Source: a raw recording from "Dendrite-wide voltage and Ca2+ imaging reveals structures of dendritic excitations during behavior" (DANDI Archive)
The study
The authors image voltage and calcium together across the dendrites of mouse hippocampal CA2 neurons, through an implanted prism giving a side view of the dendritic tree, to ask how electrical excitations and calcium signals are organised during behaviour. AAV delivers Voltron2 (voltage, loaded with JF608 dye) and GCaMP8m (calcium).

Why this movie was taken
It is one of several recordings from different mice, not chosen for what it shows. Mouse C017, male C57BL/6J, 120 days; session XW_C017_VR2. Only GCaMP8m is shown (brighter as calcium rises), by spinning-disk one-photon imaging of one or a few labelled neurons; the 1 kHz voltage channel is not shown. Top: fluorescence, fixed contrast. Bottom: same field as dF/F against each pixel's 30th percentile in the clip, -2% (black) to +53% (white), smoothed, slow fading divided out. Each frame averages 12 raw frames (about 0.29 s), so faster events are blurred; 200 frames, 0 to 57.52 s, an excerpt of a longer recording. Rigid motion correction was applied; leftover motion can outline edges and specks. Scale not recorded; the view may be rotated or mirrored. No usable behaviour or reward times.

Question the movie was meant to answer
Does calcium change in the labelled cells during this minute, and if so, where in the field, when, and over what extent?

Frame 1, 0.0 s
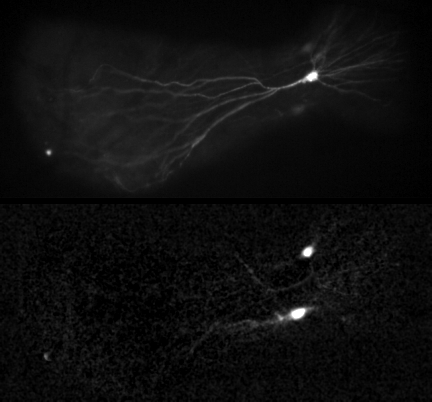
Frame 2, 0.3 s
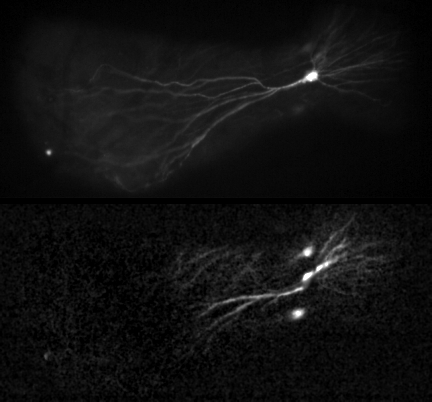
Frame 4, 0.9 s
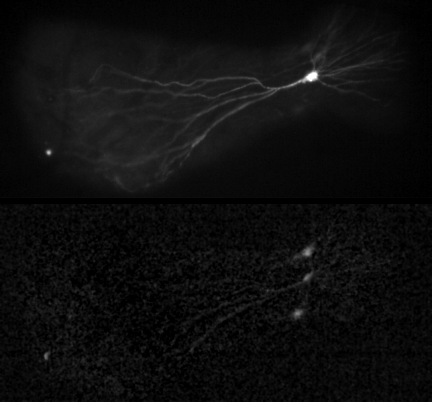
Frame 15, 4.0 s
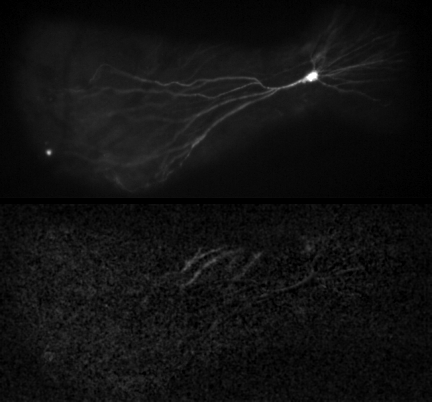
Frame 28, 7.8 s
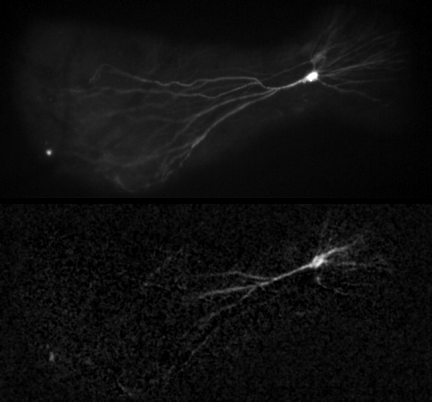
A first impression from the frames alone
The overlapping cell's isolated events each come about one frame after a different cell becomes active. Seen: outside the long episodes, its brief whole-tree events at 0.3, 12.4, 17.9 and 42.8 s follow rises in both neighbours (already up at 0.0 s), a fifth soma (12.1 s), the blurred soma (faint, 17.6 s) and the dim neuron (42.5 s). The parallel branches are also raised around each event. The leader changes but the overlapping cell stays late. Inference: these may be brief population bursts with this cell as a late participant, perhaps sharp-wave-ripple-like because the tissue is fairly still. At 42.5-42.8 s the order dim neuron then overlapping cell is the same as in the long episodes but within one frame, so time-compressed replay is a very speculative possibility. Its apparent lateness could also come from its signal being diluted by the bright cell. The 0.0 s lag is uncertain because that onset precedes the clip.

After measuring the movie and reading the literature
One neuron fires just after its neighbours
In this minute of mouse hippocampus imaging, all four brief isolated calcium flashes of one neuron (4 of 4, but 0 of 7 in its long active spells) began one movie frame, 0.29 s, after another neuron lit up, which suggests shared activity but is too few to show that this neuron is always late or that these are memory-replay ripples.

Not testable here: spike order, ripples, replay and behaviour, because voltage, field potential and the rest of the recording are missing. The order test that could be run does not support a fixed late rank.

What is seen: several CA2 neurons with separate cell bodies and dendritic trees. One, the "overlapping cell", lies against a very bright neuron that hardly changes. Outside the two long episodes it lights its whole tree four times, at frames 2, 44, 63 and 149, each at least 17 noise SD. In 4 of 4, another cell is active one frame earlier while this cell is at noise: two neighbours at clip start, a fifth soma, a faint blurred soma, and the dim pyramidal neuron. In the long episodes the count is 0 of 7. The blurred leader is faint but resembles its own later event (r=0.48, next best frame 0.42). The parallel branches are just as late in 3 of 4 events.

The lag is not dilution: the trunk, off the saturated soma, is under about 6% of its later peak in the preceding frame. Motion is small at these frames. Averaging limits timing to 0.29 s, so a short lag can look like a whole frame, but averaging cannot reverse an order. Excerpting hides the first leader's onset. An impulse fit suggests 0.35-0.5 s (inference).

Is it more than chance? Correcting for the choice of follower, "one frame earlier" gives p=0.003 and "within one frame either way" 0.070 (0.010 without the first event and branches; 0.112 if the faint soma is also dropped). Coincidence is probable, not secure. Given coincidence, never being first has probability 0.11-0.22. Five of eight clear leader onsets have no follower.

It repeats in 0 of 5 other movies; only C009 could be tested, and lags there go both ways.

A single ripple or compressed replay fits poorly. CA1 ripple spikes fall within tens of milliseconds and neither cell of a pair tends to lead (PMC8917132). Dim-then-overlapping order occurs once in isolation; the dim event at frame 28 has no follower. Ripple clusters, arousal (the image moves just after 2 of 4 events) or a calcium threshold remain possible.

Nearest known: above-chance co-activity of pyramidal cells within one second in CA3 next to CA2 (PMC8387150). Only the late rank would be new. The source paper could not be found; the record does not mention this.

Verdict: a true description of four events in one cell, most likely ordinary co-activation.

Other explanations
1. Chance alignment of sparse independent bursts. For: n=4, post hoc leaders, 5 of 8 leader onsets unfollowed, corrected +/-1 frame p=0.07-0.11 in the stricter sets. Against: one-frame-earlier p=0.0005-0.026. About 30%.
2. Single sharp-wave ripple with order inside it, or time-compressed replay. For: brief, quiet image, several cells. Against: inferred lags 0.35-0.5 s, while single-cell spikes in CA1 ripples come about 33 +/- 28 ms (PMC8917132) and modelled sharp waves last about 80 ms (PMC12356639); dim-then-overlapping order occurs once in isolation, and 1 of 2 isolated dim events (frame 28) has no follower. Untested: no field potential or behaviour. About 5%; a ripple cluster or longer burst, about 15%.
3. Apparent lateness from dilution by the bright cell. Against: dilution scales amplitude, not onset; the trunk, off the saturated soma, is under about 6% of its later peak one frame before each event. About 3%.
4. Calcium threshold: the cell spikes earlier but GCaMP8m shows it only once a burst builds. For: 3 of 4 events grow over two frames. Against: decay like the dim cell's (tau about 0.2 s). Untestable without voltage; about 20% as a contributor.
5. Processing. Frame averaging (12 raw frames) quantises time to 0.29 s and could make a short true lag look like one frame; it cannot reverse an order. The sub-frame fit argues for longer lags but assumes impulses. Excerpting censors the first leader and shows about 10% of the recording (2,400 of 24,271 raw frames). One-photon projection overlays cells in depth and can leak signal between neighbours, but leakage is simultaneous, not delayed. Motion: about 1%.
6. Arousal or movement onset. For: image displacement starts at frames 5 and 64-65, after 2 of 4 events. Against: none around 44 or 149. About 15%.
(Probabilities are judgements and not exclusive.)

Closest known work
Nearest: PMC8387150 (passages read). CA3a, next to CA2, two-photon calcium under anaesthesia and awake: co-activity within a 1-s window is above shuffled chance and pairs keep it over days. Same: sub-second co-activation of pyramidal cells. Differs: CA3, symmetric measure. What is left as new: only the possible late rank of one CA2 cell, which is not established.
PMC7987346 (passages read): sparse synchronous network events in dentate granule cells during immobility, 200 ms window. Different region; no rank order in the passages read.
PMC8917132 (passages read): multi-cell patching in CA1 ripples; order varies with prior inhibition, and neither cell of a pair tends to depolarise first (0.063 +/- 41 ms). Differs: CA1, ten-fold shorter lags; argues against a fixed rank inside ripples.
PMC12356639 (passages read): cites Hunt et al. 2018 for athorny CA3 cells firing before thorny cells in sharp waves, and models it. A cell class can be systematically late; CA3, slices and model, shorter time scale.
PMC12517686 (passages read): CA1 ensembles synchronous within about 25 ms, not tied to contralateral ripples; brief ensembles need not be ripples.
PMC13475495 (not opened; start of abstract seen): CA3 dendritic calcium events in navigation; not order among cells.

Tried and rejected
Ten-component demixing merged the overlapping cell with the parallel branches, and the upper and lower somas with each other; ROI traces were used instead. The impulse fit fails for parallel branches, the dim event at 28 and the blurred event at 164 (intervals too wide). The first shuffle placed events independently and gave p as low as 0.0001; replaced by joint circular shifts and by separate shifts corrected for the choice of follower. Lagged correlation in quiet frames agrees for dim, fifth and blurred (positive at lag one), but parallel branches peak at lag zero and the lower soma shows nothing. In C009 one component seemed to follow another, but the frames show one cell split in two. Dim-soma rises of 4-9% during overlapping-cell events are probably spill-over from that cell's basal dendrites.

